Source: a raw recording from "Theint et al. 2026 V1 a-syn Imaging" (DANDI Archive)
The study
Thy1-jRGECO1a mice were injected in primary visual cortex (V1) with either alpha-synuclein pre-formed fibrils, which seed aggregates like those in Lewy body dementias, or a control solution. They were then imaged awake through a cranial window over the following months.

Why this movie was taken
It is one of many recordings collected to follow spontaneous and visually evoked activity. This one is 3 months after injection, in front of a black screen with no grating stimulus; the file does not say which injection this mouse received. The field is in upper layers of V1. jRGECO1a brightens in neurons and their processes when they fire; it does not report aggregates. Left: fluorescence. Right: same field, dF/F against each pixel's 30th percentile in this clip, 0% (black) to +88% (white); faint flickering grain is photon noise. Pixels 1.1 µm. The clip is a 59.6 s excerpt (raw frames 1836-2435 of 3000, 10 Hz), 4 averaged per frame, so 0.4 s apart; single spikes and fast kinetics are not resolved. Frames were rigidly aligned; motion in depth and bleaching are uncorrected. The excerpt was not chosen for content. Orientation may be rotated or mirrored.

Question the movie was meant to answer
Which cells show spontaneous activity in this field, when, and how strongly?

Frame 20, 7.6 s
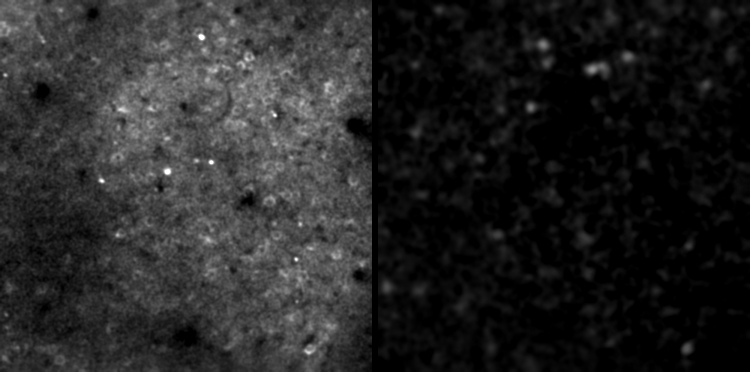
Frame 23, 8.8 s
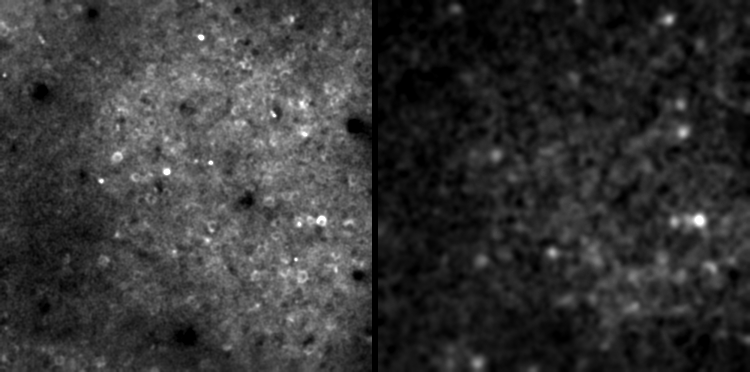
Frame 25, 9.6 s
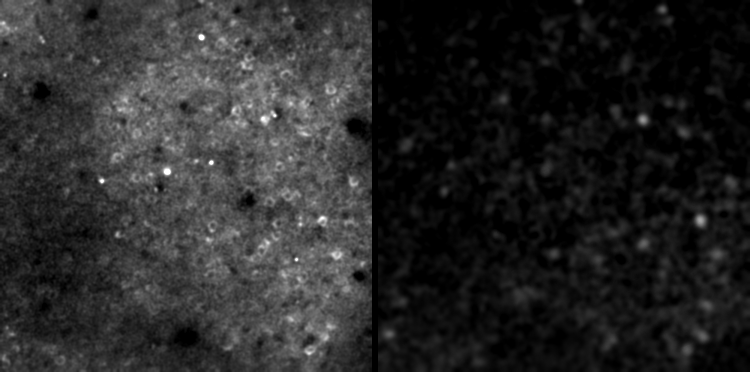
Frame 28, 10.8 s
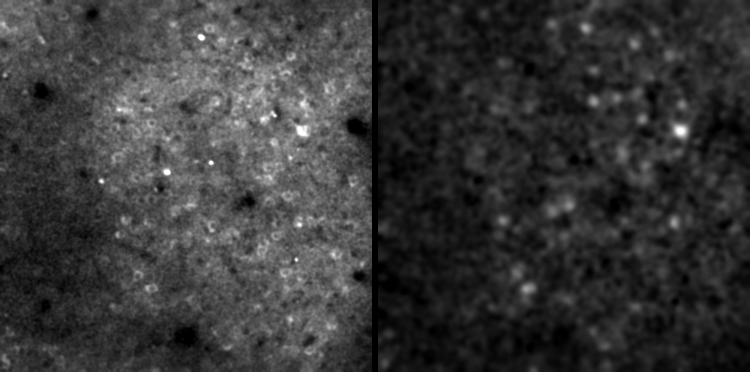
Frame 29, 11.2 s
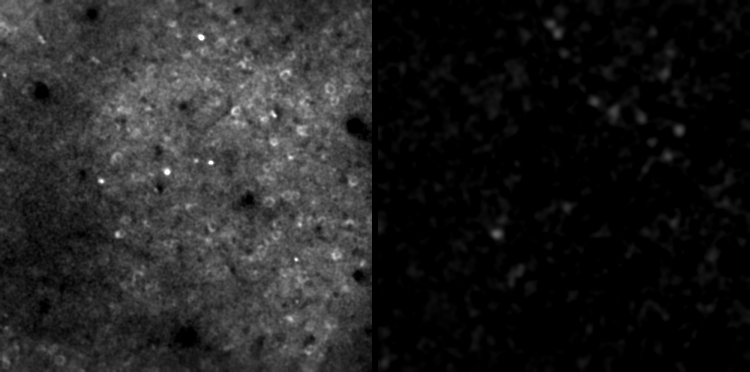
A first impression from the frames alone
One neuron beside a steady bright body recurs through the whole clip; its episodes were noted separately and never linked. Seen: a soma-sized dF/F spot returns at the same place at 4.8 s (strong), 9.6, 10.8, 28.8 (faint), 32.0, 32.8 and 56.0 s. The notes describe several of these as 'a soma beside a steady bright body' without identifying them as one cell. At 4.8 s it is also bright in fluorescence. Two other strongly active somata, the trio cell and the 28.8 s cell, flank a different steady body. Inference: recurrently active neurons may be enriched next to these compact bodies, for example if the bodies mark stressed or high-expressing neighbours. Chance, use of the bodies as landmarks, and sub-pixel motion of a very bright object are serious rivals.

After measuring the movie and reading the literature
An active neuron beside a bright speck
One neuron in a mouse's visual cortex really does light up again and again through the minute-long clip, but its place about 12 µm from a steady bright speck is what chance would allow, and active neurons are not detectably more common around such specks.

Untested, and first: the bodies' identity cannot be determined here, and the spatial test is weak. Within those limits the recurrent neuron is real and the link to bright bodies has no support.

All seven of seven listed episodes are one place. Each peaks within about 1 px of x 264, y 119, with dF/F of 0.38-0.86 against a quiet-frame SD of 0.068. The trace exceeds 4 SD in 28 of 150 frames, in 12 runs, including strong unlisted peaks at 10.4, 28.0, 30.8 and 55.6 s. The footprint is about 9 µm, soma-sized. The cell is among the field's most active but not an outlier: 1st-3rd by onsets, 6th-10th by active frames.

Motion does not explain recurrence. The trace is uncorrelated with field shift and body position, and the six control positions around the body that do not overlap the cell stay quiet. Three of the seven listed frames (4.8, 10.8, 32.8 s) are poorly matched to the mean, so their amplitudes may be partly motion; other strong events, such as 9.6 and 55.6 s, are well matched.

The geometry was overstated. A dark gap separates soma and body, whose centres are about 12 µm apart; the body lies against a dark spot, possibly a vessel. The other two cited cells are about 23 µm from theirs.

One of the ten most active cells lies within 12 px of a body, which random positions match 19% of the time. Sites and onsets 6-20 px from the eight bodies equal chance (p 0.46-0.91), as they do for seven bodies in mouse 432. Against this reading: a weak fall of onsets with distance at the loosest threshold (rho -0.14, p 0.02), a nominal excess from two adjacent bodies in mouse 408's other 3-month clip, and one nominal p of 0.033 in mouse 969. None held across thresholds or body lists, and none is corrected for the many tests. Power is 34% for four planted neighbours and 74% for six, so a small effect is not excluded.

Ordinary origins for the bodies are available but only inferred. jRGECO1a accumulates as bright, poorly responsive lysosomal puncta, also in Thy1-jRGECO1a lines; perivascular autofluorescence is equally plausible for this one. The channel does not report alpha-synuclein and the injection is unknown. The preprint could not be opened. The nearest published distance test, around amyloid plaques, found only a non-significant trend.

Conclusion: a normally active neuron beside a landmark, in one minute of one field.

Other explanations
1. Neurons near the bodies are more active (the reader's inference): about 4%. For: this cell, the weak rho, nominal results in rec_16235986 and rec_16236292. Against: no excess in the main movie or rec_16236015; 2 of the 3 cited cells are 21 px away. Underpowered.
2. The spot is motion of a bright object or cell in depth: about 2% overall. For: 3 of 7 listed frames are poorly matched, and the body dims at frame 13. Against: near-zero correlations, a stable centroid, multi-frame runs, strong events in well-matched frames.
3. Soma and body belong to one cell: about 5%. For: only 12 µm apart. Against: body does not brighten with the soma (r -0.20), though its core is clipped at display white, hiding small changes; dark gap.
4. Random noise: under 1%. Most peaks reach 5-11 times frame noise at one place.

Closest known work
Nearest, PMC4846379 (passages opened): jRGECO1a forms bright puncta colocalising with LAMP-1; in vivo, 90% higher baseline and 20% lower peak dF/F than the surrounding soma. Same: bright, poorly responsive bodies with this indicator. Differs: inside somata, not beside an active neighbour. 
PMC6181368 (passages opened): lysosomal accumulation reported in Thy1-jRGECO1a lines. 
PMC8651654 (passages opened): nearest test of the inference; neurons within 40 µm of amyloid plaques show only a non-significant trend to higher activity. Differs: stained plaques, 3D distance. 
PMC8643497 (passages opened): raised spontaneous activity after alpha-synuclein fibril seeding; passages read give no distance-to-inclusion analysis. 
PMC11733020 (abstract opening only): hyperexcitable aggregate-bearing neurons, not neighbours. 
Left as new: nothing beyond the coordinates of one active cell.

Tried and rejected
A loose first test (36 'bodies', 340 sites) gave fewer active sites near bodies (p near 1 at the shortest distance); rejected because the list included ordinary somata and masking removed sites. A stricter automatic list and a hand-checked list with sign-inverted controls replaced it. Body (300,224) varies most (CV 0.11) and may be a responsive cell; dropping it changes nothing. In rec_16236015 the loosest threshold let through 29 inverted sites of 232, so only stricter ones are trusted. My first draft said all later events fall in well-matched frames; a check shows frames 28 and 83 do not, and I corrected it.
Not run: all 3000 raw frames, and staining of the bodies (neither is available here).
Processing: averaging four frames and smoothing cannot place recurrent peaks at one spot, but hide fast kinetics, may merge events and blur fine motion; rigid alignment leaves depth motion; the 30th-percentile baseline exists only for this excerpt. Recurrence across one minute says nothing about the other four minutes.

